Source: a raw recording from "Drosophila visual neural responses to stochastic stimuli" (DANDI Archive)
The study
The authors manipulate single neuron types in the fly's motion-detection circuit, mainly through ion channel expression, and ask how the timing of excitatory and inhibitory inputs relates to the speed tuning of the direction-selective T4 (light-edge) and T5 (dark-edge) cells. T4 receives inhibition from Mi4 and the amacrine cell CT1.

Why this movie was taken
It is one of many recordings comparing manipulated and control flies; it was not chosen for what it shows and may be uneventful. A living female fly's optic lobe is imaged by two-photon microscopy (930 nm). T4 and T5 carry GCaMP6f (brighter when calcium rises); CT1 synaptic output is blocked by tetanus toxin. Left: fluorescence, fixed contrast. Right: dF/F against each pixel's 25th percentile in this clip, -35.9% (black) to +294.8% (white), dim pixels damped. The session used visual stimuli, but which were shown, and when, is not stored. Clip 0 to 59.69 s, 195 frames, each averaging 4 raw frames (about 0.31 s) at the stated 13 Hz (the series header says 3 Hz, taken as an error); only raw frames 1-780 of 12762. 1 px smoothing; apparently already motion-corrected, so black margins and jumps may occur; bleaching uncorrected. Horizontal stripes or uniform flicker are probably stray stimulus light. No scale; orientation may be rotated or mirrored.

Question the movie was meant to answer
With CT1 output blocked, where and when does calcium change in T4 and T5 neurons during a visual-stimulus session?

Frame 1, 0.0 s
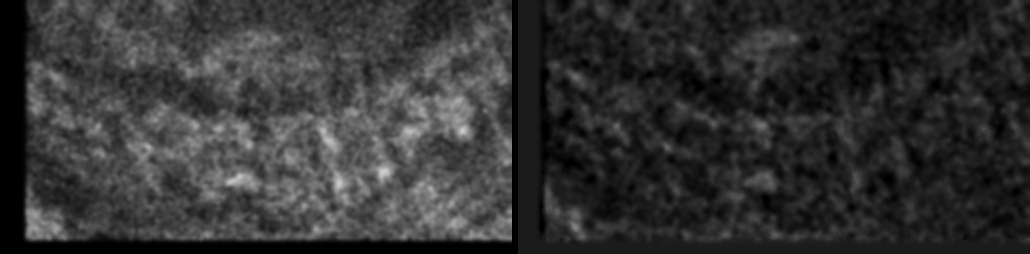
T4 and T5 cells are the first strongly direction-selective neurons in the fly's motion pathway, and here GCaMP6f reports their calcium. T4 dendrites in the innermost medulla compare inputs from neighbouring columns for moving light edges, while T5 dendrites in the outer lobula do so for dark edges. In other work, both send axons to the lobula plate, where four layers each carry one preferred direction. Delayed, spatially offset inhibition helps suppress motion in the non-preferred direction. CT1, a single large GABAergic cell per optic lobe with nearly independent terminals in each column, supplies part of it to both types. Tetanus toxin cleaves synaptobrevin, so CT1 should release little transmitter here; T4 still has Mi4. The question is whether responses become larger, longer or differently tuned to speed.

At this moment the population is near its resting level. The labelled processes form a curved, patchy band, separated by a dimmer strip from a fainter band; these are probably neuropil layers with bundled arbors, but I cannot assign them to T4, T5 or a lobula plate layer. dF/F is low nearly everywhere, with only small, weak patches slightly raised, which could be modest local calcium or photon noise. Losing CT1 output therefore has not left these cells in obvious widespread overactivity, although dF/F hides any steadily raised baseline.

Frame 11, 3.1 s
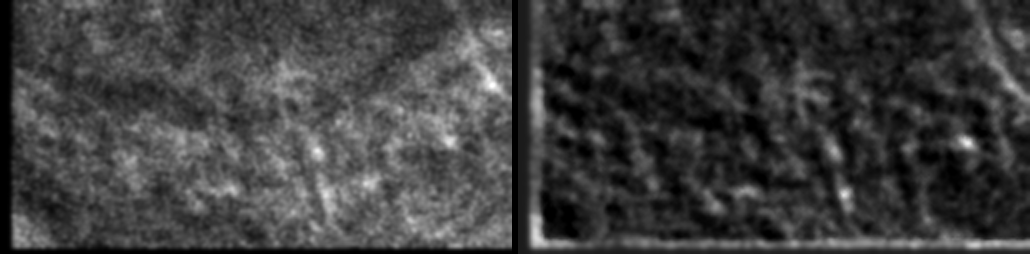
The T4 and T5 population stays near rest for about 2.5 s, and then the whole recorded picture slides sideways. The small raised patches seen at the start fade within about a second, apart from a weak one at the field's lower corner, so they give little evidence of calcium signalling.

At 3.1 s dF/F fills with paired bright and dark texture and with thin processes crossing the main band. The arbors have not changed: shifted back by roughly 2% of the field's width, they match their resting pattern as well as in the quiet frames, and nearly all of the texture disappears. The motion-correction margins move with the tissue, so much of this shift probably comes from the frame alignment, with some brain movement added. The process crossing the main band is a neurite that is bright at rest and now lies over dimmer baseline.

One rise outlasts the realignment. An oblique fibre at the far end of the band roughly doubles in brightness, with a weaker patch in the fainter band. This could be brief calcium in a few neurites or a slight change of depth; it is too isolated to call a visual response or an effect of silencing CT1.

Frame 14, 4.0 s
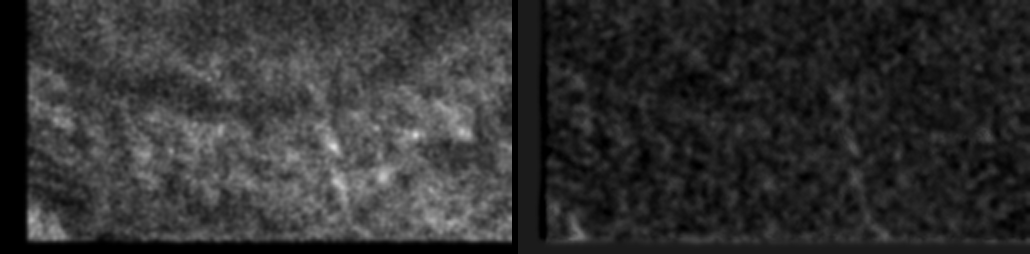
The T4 and T5 arbors show low dF/F again within about a second, mainly because the picture slides back into register. The paired texture fades as the margins return, and the process crossing the band stays bright in raw fluorescence throughout, as a neurite that is bright at rest should. By 4.0 s it lies over pixels whose baseline is already high, so its dF/F nearly vanishes.

The oblique fibre at the far end behaves differently. Its own brightness falls step by step from 3.1 to 4.0 s, even when the sideways shift is allowed for. That would suit a small calcium transient being cleared, though a slight change of depth could look the same. The weaker patch in the fainter band is gone by 3.7 s.

The other bright spots were therefore mostly displaced neurites. No clear visual response is evident, so this interval does not test the loss of CT1 output.

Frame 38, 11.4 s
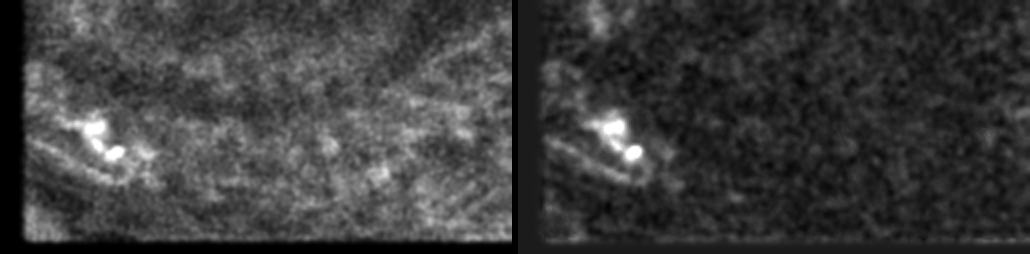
T4/T5 arbors now give the first convincing calcium signals of the clip, in small groups and not across the whole population. The tissue stays near rest until about 8.9 s, and a faint, broad rise begins at 9.2 s. A compact patch in the fainter band then brightens in place to slightly more than twice its baseline at 10.5 to 10.8 s, with weaker patches elsewhere in that band and toward one end of the main band. They have nearly faded by 11.1 s.

At 11.4 s a compact cluster at the opposite end of the main band is far brighter, at about three times its baseline, with a thin curved neurite lit beside it and a further patch in the fainter band. The surrounding neuropil keeps its position and pattern, so calcium entry explains both the cluster and its neurite, probably part of the same active cells.

Because T4 and T5 map visual space, the change of site could reflect a stimulus reaching different columns, probably exciting arbors in both bands. Stimulus timing is unknown, and without a matched control the size of this response cannot be attributed to silencing CT1.

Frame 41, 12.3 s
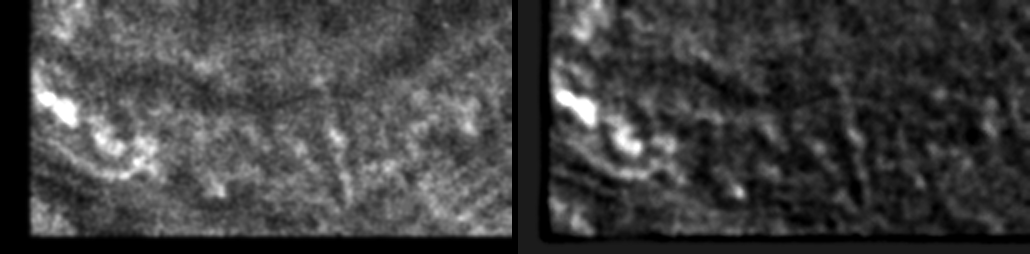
T4/T5 activity spreads along the end of the main band, lighting neighbouring arbor groups one after another. The first cluster peaks at 11.7 s, with smaller foci lit on its inner side. At 12.0 s two new groups appear closer to the field's edge while the first cluster is still in place but weaker, and by 12.3 s the newer pair dominates. Because the original spots hold their positions as others switch on, this is not simply one bright structure sliding sideways.

Such an order would fit an edge crossing neighbouring points in visual space and driving successive columns, but one pass with unknown stimulus timing cannot show that. The curved neurite brightens and fades with the first cluster, so calcium probably contributes to its signal too.

The picture shifts sideways from about 11.7 s, which produces the paired texture and brings the process crossing the band back into dF/F. The handover does not depend on it: the groups peak in the same order after the shift is taken out. Its spread cannot be attributed to blocking CT1.

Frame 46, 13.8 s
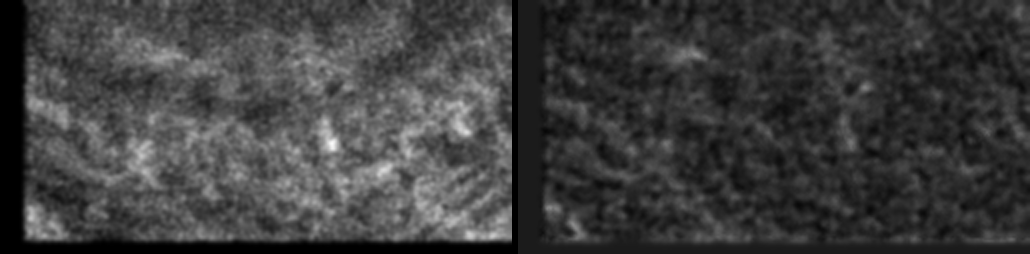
T4/T5 calcium falls back within about 1.5 s, but not everywhere at once. The groups nearest the field's edge lose much of their signal by 12.6 s, while the innermost group of the same row stays strong until 12.9 s and is still visible in the next two frames. In the fainter band the active patch moves steadily inward, from close to the edge at 11.7 s to successive sites at 12.9 s and 13.2 s, and the last of these is the strongest signal left at 13.5 s.

These spots fade largely in place, so calcium clearance and GCaMP6f decay probably explain most of the decline. In the fainter band the successive sites fit a stimulus crossing neighbouring columns. In the main band the order is less simple, since groups nearer the edge were lit after the first cluster. A thin neurite running away from the innermost group is also lit at 13.2 to 13.5 s, probably from the same active cells.

The picture remains shifted sideways until about 13.5 s, but the order of peaks is unchanged once that is allowed for. Strong activity ends promptly despite blocked CT1 output, though without a control or stimulus timing a subtler prolongation cannot be excluded.

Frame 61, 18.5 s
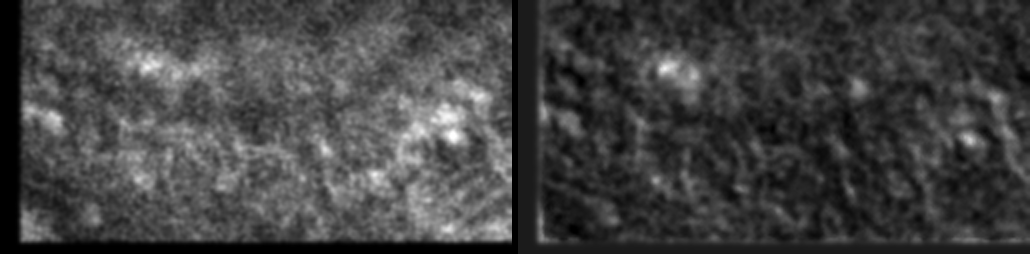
T4/T5 arbors do not fall fully silent but show a series of small local events. At 14.5 s two close foci light up low in the middle of the main band, and fibres near one end brighten with them. By 14.8 to 15.1 s these foci have given way to spots toward the opposite end of the band. At 16.6 to 16.9 s groups at both ends brighten briefly. A patch in the fainter band then rises, weak at 17.8 s and strong from 18.2 to 18.5 s. It lies close to where the last signal faded around 13.5 s, so the same or neighbouring columns were probably driven again.

Under these events the whole field is brighter than at the start, by up to about a quarter near 14.8 and 16.6 s. The dim strip rises too, so stray stimulus light may explain much of this, although diffuse calcium could add to it.

Thin oblique lines appear in dF/F when the picture shifts sideways, but the compact sites stay raised without that shift, which favours calcium entry. Strong activity remains sparse and each focus lasts only briefly, so blocking CT1 output has not produced strong sustained calcium in these arbors, though spontaneous and stimulus-driven events cannot be separated.

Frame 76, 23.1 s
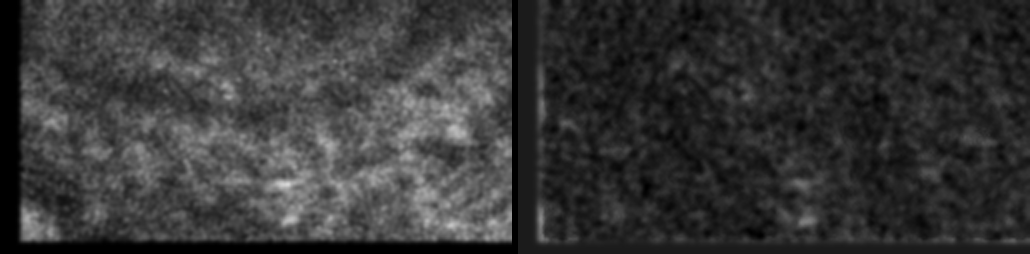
T4/T5 activity dies away in the fainter band while a cluster of arbors at one end of the main band stays active for longer. The fainter-band patch, strong at 18.5 s, declines from 19.1 s and is nearly gone by 20.6 s. The main-band cluster rises from 18.8 s and changes as it goes: one focus leads until about 19.4 s, and neighbouring foci farther along take over by 20.3 s. That shift within the cluster would fit adjoining columns being driven in turn, though stimulus timing is unknown. The cluster has largely subsided by 21.5 s.

A second, weaker rise follows in the same cluster at 21.8 to 22.2 s. The picture is displaced sideways both then and from 19.1 to 20.6 s, which explains the paired texture and the process crossing the band. The cluster stays raised at its own sites when the displacement is allowed for, so calcium entry is the better explanation for both rises.

By 23.1 s the cluster is nearly quiet, and two small, weak spots have appeared midway along the main band, probably different columns becoming active. Signals still subside within seconds despite blocked CT1 output, but this cannot show whether their duration is normal.

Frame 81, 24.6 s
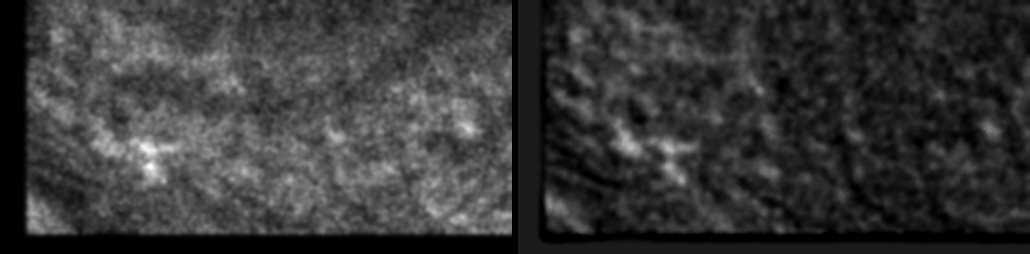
T4/T5 activity shifts to another part of the map, and arbor groups at one end of the main band become active in sequence. The two midband spots from 23.1 s peak at 23.4 s, at about twice their baseline, and have mostly faded by 23.7 s. The tissue hardly moves then, so this was probably a brief local calcium signal.

At 24.0 s groups near the field's edge light up. By 24.3 s the next group inward is stronger and patches in the adjacent fainter band are at least as bright. By 24.6 s the edge group has faded and the innermost groups dominate, also bright in raw fluorescence. Each group keeps its place as the balance moves inward, which favours calcium entry in successive columns, as a moving edge would probably produce.

The picture slips sideways from 24.0 s and the process crossing the band returns to dF/F, but the inward order remains when the slip is removed. The activity remains local despite blocked CT1 output, and its direction tuning cannot be judged from one pass.

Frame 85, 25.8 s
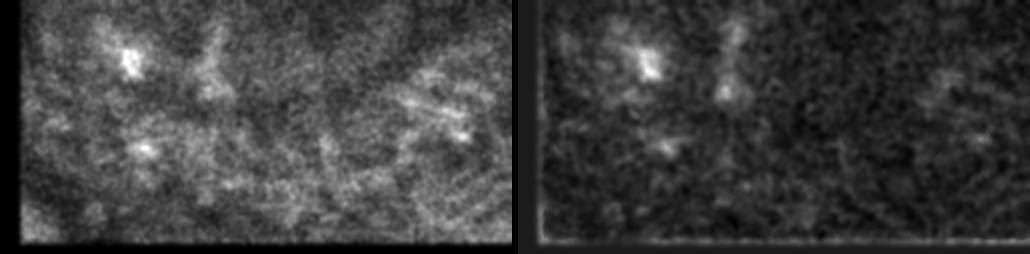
T4/T5 activity passes from a row of main-band groups to sites in both bands. The groups active at 24.6 s have lost most of their signal by 25.5 s. Two spots midway along the main band rise at 24.9 to 25.2 s, at the same places that flashed at 23.4 s, so the same columns were probably driven again; they then fade.

At 25.5 s a compact patch switches on in the fainter band and strengthens by 25.8 s to nearly three times its baseline. A main-band spot rises in step with it. A neighbouring elongated arbor, faint from 24.9 s, brightens more gradually, most at its end nearer the main band.

The picture slides back into register between 25.2 and 25.5 s, which removes the paired texture. The new sites still rise when that shift is allowed for, and they hold their places while brightening in raw fluorescence, so calcium entry is well supported. The joint rise in two bands could reflect a shared drive, or T4/T5 branches of the same cells; that is a guess without stimulus timing and layer markers. With CT1 output blocked, activity is still confined to small groups.

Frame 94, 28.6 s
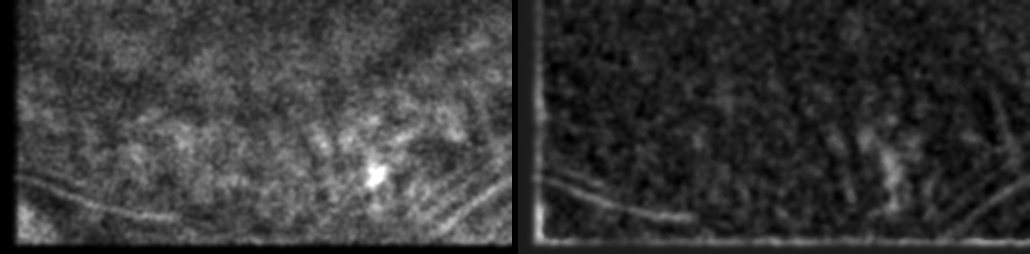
T4/T5 arbors that became active together now recover at different rates, while new neurites light up elsewhere. The elongated arbor peaks at 26.5 s, brightest at its end nearer the main band, and has lost most of its signal by 27.1 s. The neighbouring fainter-band patch declines more slowly, is weak by 28.0 s and gone by 28.6 s. The main-band spot also peaks at 26.5 s and fades by 28.3 s. This staggered decay fits separate groups driven for different times, followed by calcium clearance.

Arbors at the opposite end of the field rise from 26.5 s, peak at 27.4 s and fade by 28.3 s. A long curved fibre brightens along its whole length, reaching about twice its baseline at 27.1 s, then declines over about two seconds. It barely moves while doing so and the neuropil around it is unchanged, so it is more likely a T4/T5 neurite filling with calcium than one moving into focus.

A branched main-band structure rises from 27.7 s and is strongest at 28.3 to 28.6 s, also in place. The fainter-band signals lasted about two to three seconds, but blocked CT1 output cannot be credited without a control.

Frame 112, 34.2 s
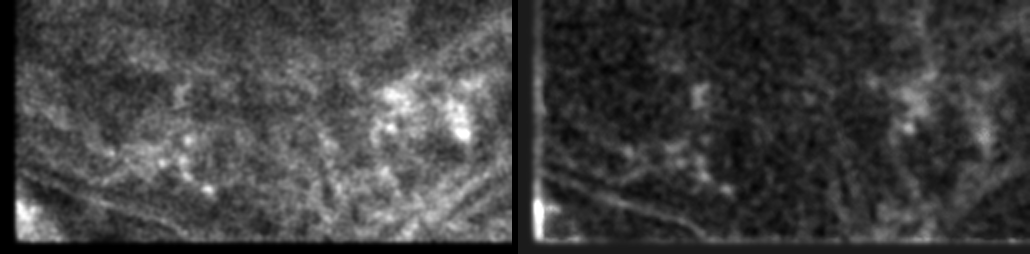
T4/T5 arbors show a few small events in turn, then two groups at one end of the labelled neuropil become strongly active. The branched signal left at 28.6 s is gone by 29.5 s. From 29.5 to 30.8 s a small spot low in the main band is raised, peaking at 30.5 s, with a curved fibre lit as far as that spot, perhaps a neurite and its ending. At 31.4 s a thin neurite with two foci brightens near the same end and stays raised until about 33.2 s, perhaps one cell or column active alone.

At 33.2 s the arbors nearest the opposite edge begin to brighten. They peak at 33.5 s, and a second group farther inward peaks from 33.8 s, so the drive probably reached neighbouring columns in turn. A chain of puncta at the other end of the field rises over the same second and is strongest at 34.2 s.

The tissue is almost stationary from 33.5 to 34.2 s, so all of these are better explained by calcium entry than by displacement. Long fibres lit at 34.2 s may be neurites of active cells. The weak activity beforehand again argues against continuous overactivity with CT1 output blocked.

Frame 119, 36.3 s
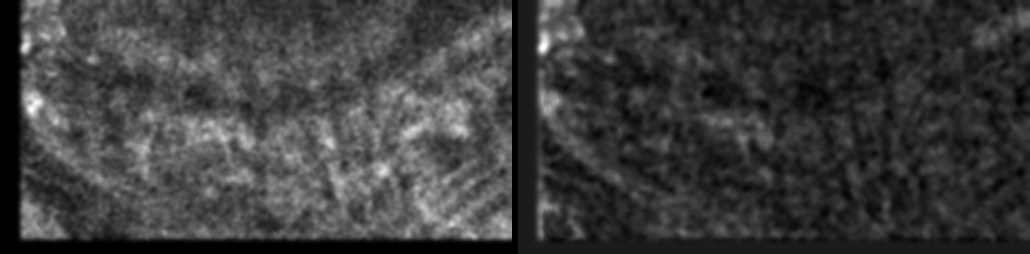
T4/T5 calcium falls in the two groups that had just become active, and activity moves to other sites. The inner group holds its level until 34.8 s, drops by half at 35.1 s and is weak by 35.4 s. The group nearer the edge outlasts it slightly: its inner focus peaks at 34.8 s and is weak by 35.4 s. Both decline with little tissue movement, which favours calcium clearance. The puncta chain at the opposite end fades sooner, by 35.1 s, in a calcium-like decline without displacement.

Thin neurites below the inner group brighten from 34.2 to 34.5 s and stay raised until about 35.7 s, after the group itself has dimmed. They keep their places, so calcium persisting in neurites of active cells is a good explanation.

From 35.4 s a focus midway along the main band rises, peaks at 36.0 s and persists at 36.3 s. Small groups at the far edge grow from 35.1 s and are strongest at 36.3 s, although the shifting margin makes their baseline less certain. The paired texture at 35.7 s comes from a sideways slip. Different columns are therefore probably active in turn, and activity again ends quickly where it began, despite blocked CT1 output.

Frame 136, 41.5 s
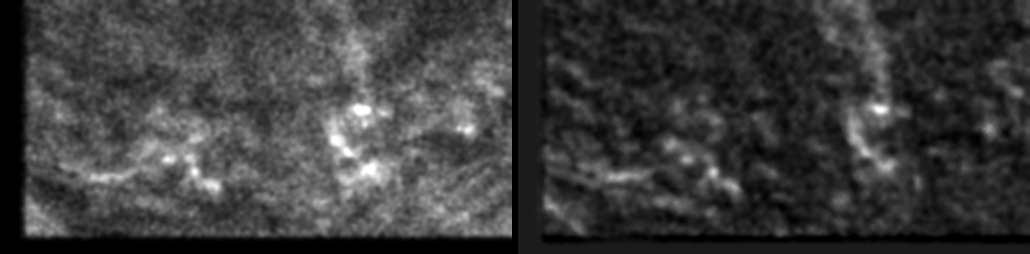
T4/T5 arbors fall quiet for about 2 s, then become active in a linked set of sites spanning both bands. The edge groups strongest at 36.3 to 36.6 s and the midband focus fade through 37.2 s and are weak by 37.8 s. Only a weak fainter-band patch is raised at 39.1 to 39.4 s. The faint texture at 38.8 and 39.7 s is mainly sideways slip.

A compact main-band patch and a focus in the fainter band begin to rise together at 40.0 s and are clear by 40.6 s, against otherwise flat dF/F. By 40.9 s a strand joins them across the dim strip, and by 41.2 s a curved chain beside the patch is bright too. This spread along connected structures fits neurites of active cells or a column's bundle filling with calcium.

A second set of puncta farther along the main band lights up from 41.2 s together with a thin neurite leading to it. They stay bright when the sideways slip is allowed for. The puncta match the chain active near 34 s, so the same arbor was probably driven again. Near-simultaneous activity at separate sites could reflect a shared stimulus, and the silence beforehand again shows no sustained strong activity with CT1 output blocked.

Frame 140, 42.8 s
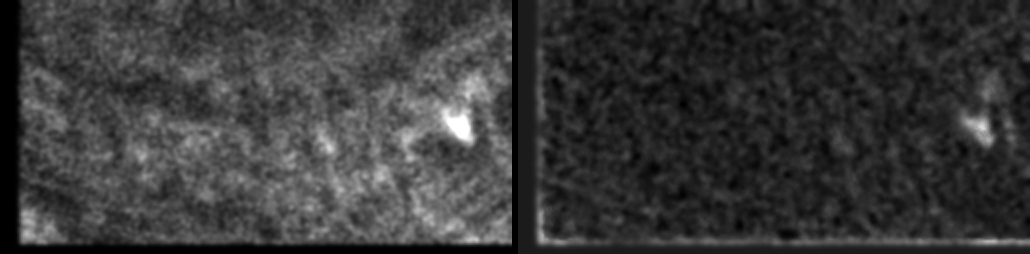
T4/T5 activity drains from the linked sites in sequence and then reappears in one group near the opposite end of the main band. The strand into the fainter band halves by 41.8 s. The main-band patch and the curved chain follow at 42.2 s. The puncta farther along the band and the neurite leading to them decline last: they are still near their peak at 41.8 s, clearly raised at 42.2 s and almost flat only by 42.8 s.

These declines remain when the picture's sideways slip is removed, so calcium clearance and GCaMP6f decay explain them well. The shared decline of puncta and neurite supports the idea that they belong to the same active cell or cells.

The new site contains a spot that is bright at rest, and its faint dF/F before 42.5 s was mostly displacement. Its real rise begins at 42.5 s and is sharp at 42.8 s, with a weaker patch beside it and otherwise quiet neuropil, which favours calcium entry. It lies at the same place as one of the groups active near 34.5 s, so a stimulus may have reached those columns again. With CT1 output blocked, activity remains local and brief.

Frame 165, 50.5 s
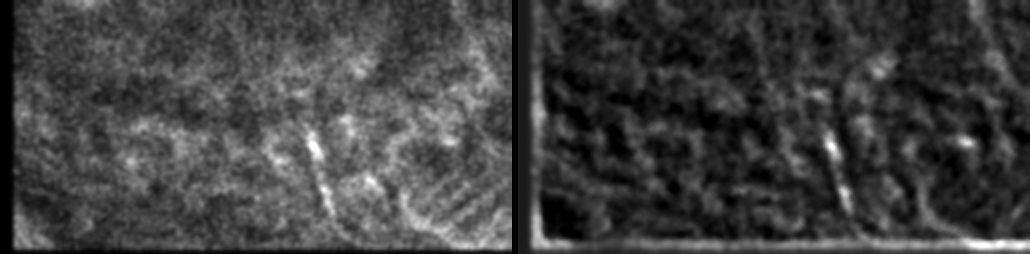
T4/T5 calcium returns to rest, stays low for about 6 s, and then rises in a new group of arbors. The main-band focus fades over two to three frames and is at baseline by 43.7 s. A spot there remains bright in raw fluorescence, so the site probably holds arbors that are bright at rest, and calcium added a brief rise to them. Only weak signals follow, in a fainter-band patch at about 44.0 to 46.5 s and a midband spot at 44.9 s.

The process crossing the band returns to dF/F at 48.0 and 48.3 s with fine texture, but this is mainly a sideways slip of a neurite that is bright at rest.

At 49.8 s, before any large slip, two arbor patches beside that process brighten in place, and at 50.2 s they are joined by the process itself. At 50.5 s a compact fainter-band patch rises to more than twice its baseline, and it too survives realignment. These are probably calcium signals, while most of the paired texture at 50.5 s comes from the slip. The long quiet stretch argues against persistent strong activity with CT1 output blocked, though it may simply reflect no effective stimulus.

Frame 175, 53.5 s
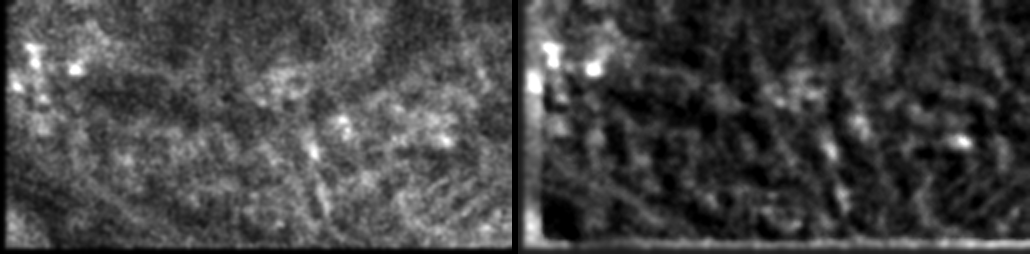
T4/T5 activity shifts from the middle of the neuropil to its far end, with the two overlapping in time. The fainter-band patch seen at 50.5 s is strongest at 51.4 s and declines over the next second or more. A compact main-band group close to it rises alongside, peaks at 51.4 s, holds to 52.3 s and then weakens slowly. Their joint activity fits a shared drive to sites in both bands. Nearby thin fibres are also raised, either as active neurites or through a slight change of depth.

At the opposite end of the field, the outermost site rises from about 51.4 s, though the shifting margin makes its baseline unreliable. Two groups farther inward appear sharply at 52.9 s and strengthen in place to more than three times their baseline by 53.5 s, which favours calcium entry, perhaps as a stimulus drives other columns. Another weaker fainter-band patch near the middle is raised from 52.6 s.

The picture stays displaced sideways throughout, which explains the paired texture. The small main-band spot that persists farther along is a structure bright at rest and displaced, since it shows no rise once realigned. With CT1 output blocked, strong signals are still confined to small groups.

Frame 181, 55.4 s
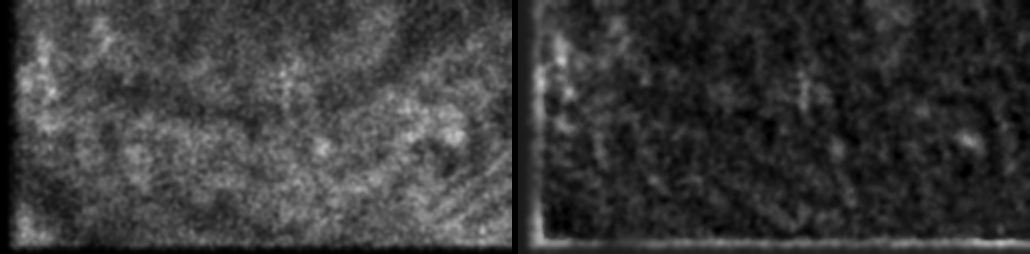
T4/T5 calcium declines in the groups that had just become active at the field's end, with neighbouring groups falling on slightly different schedules. The group nearer the edge peaks at 53.8 s and then dims steadily. The inner group dips at 54.2 s, is bright again at 54.5 s, and then falls to a weak level by 55.4 s, so it may have been driven twice in quick succession. At 55.4 s the edge group still has about half of its peak signal.

The picture is displaced by a nearly constant amount until 54.8 s and slides partly back by 55.4 s. The declines happen in place when that is allowed for, which favours calcium clearance and GCaMP6f decay as the drive ends. The small main-band spot farther along loses its dF/F as the picture slides back and shows no rise of its own, so it was raised by displacement.

The edge group stays above half its peak for about two and a half seconds despite blocked CT1 output, but whether that is prolonged needs a control with the same stimulus.

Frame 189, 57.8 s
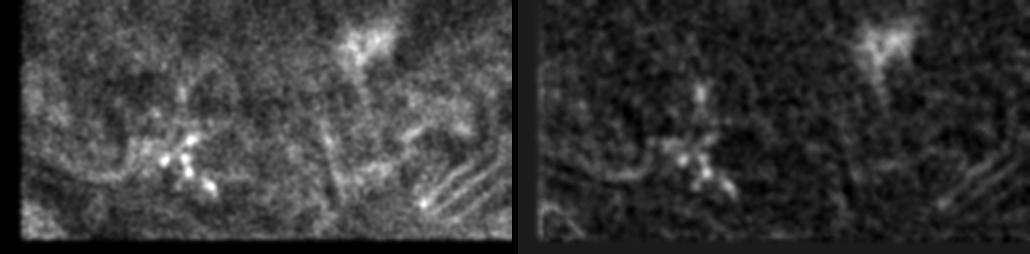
T4/T5 arbors produce three distinct local calcium events in quick succession. At 56.0 s a main-band patch with a looped outline lights up together with a focus across the dim strip, and at 56.3 s a faint strand joins them, probably neurites of a shared column. The fainter-band focus is brightest at 56.0 s and gone by 56.9 s. The main-band patch holds to 56.6 s and has halved by 56.9 s, leaving a spot that is bright at rest. Other neuropil stays flat in dF/F at 56.3 to 56.9 s, which makes refocusing an unlikely cause.

A separate fainter-band patch starts at 57.2 s and is strongly active at 57.5 s, tapering toward the main band as an arbor narrowing into its neurite would.

At 57.8 s a chain of puncta farther along the main band switches on within one frame, with a curved neurite leading to it. The tissue has moved little, and the puncta repeat the pattern seen near 34 and 41.5 s, so the same arbor is probably active for a third time; displacement cannot explain it. The first event fell from its peak within about a second despite blocked CT1 output.

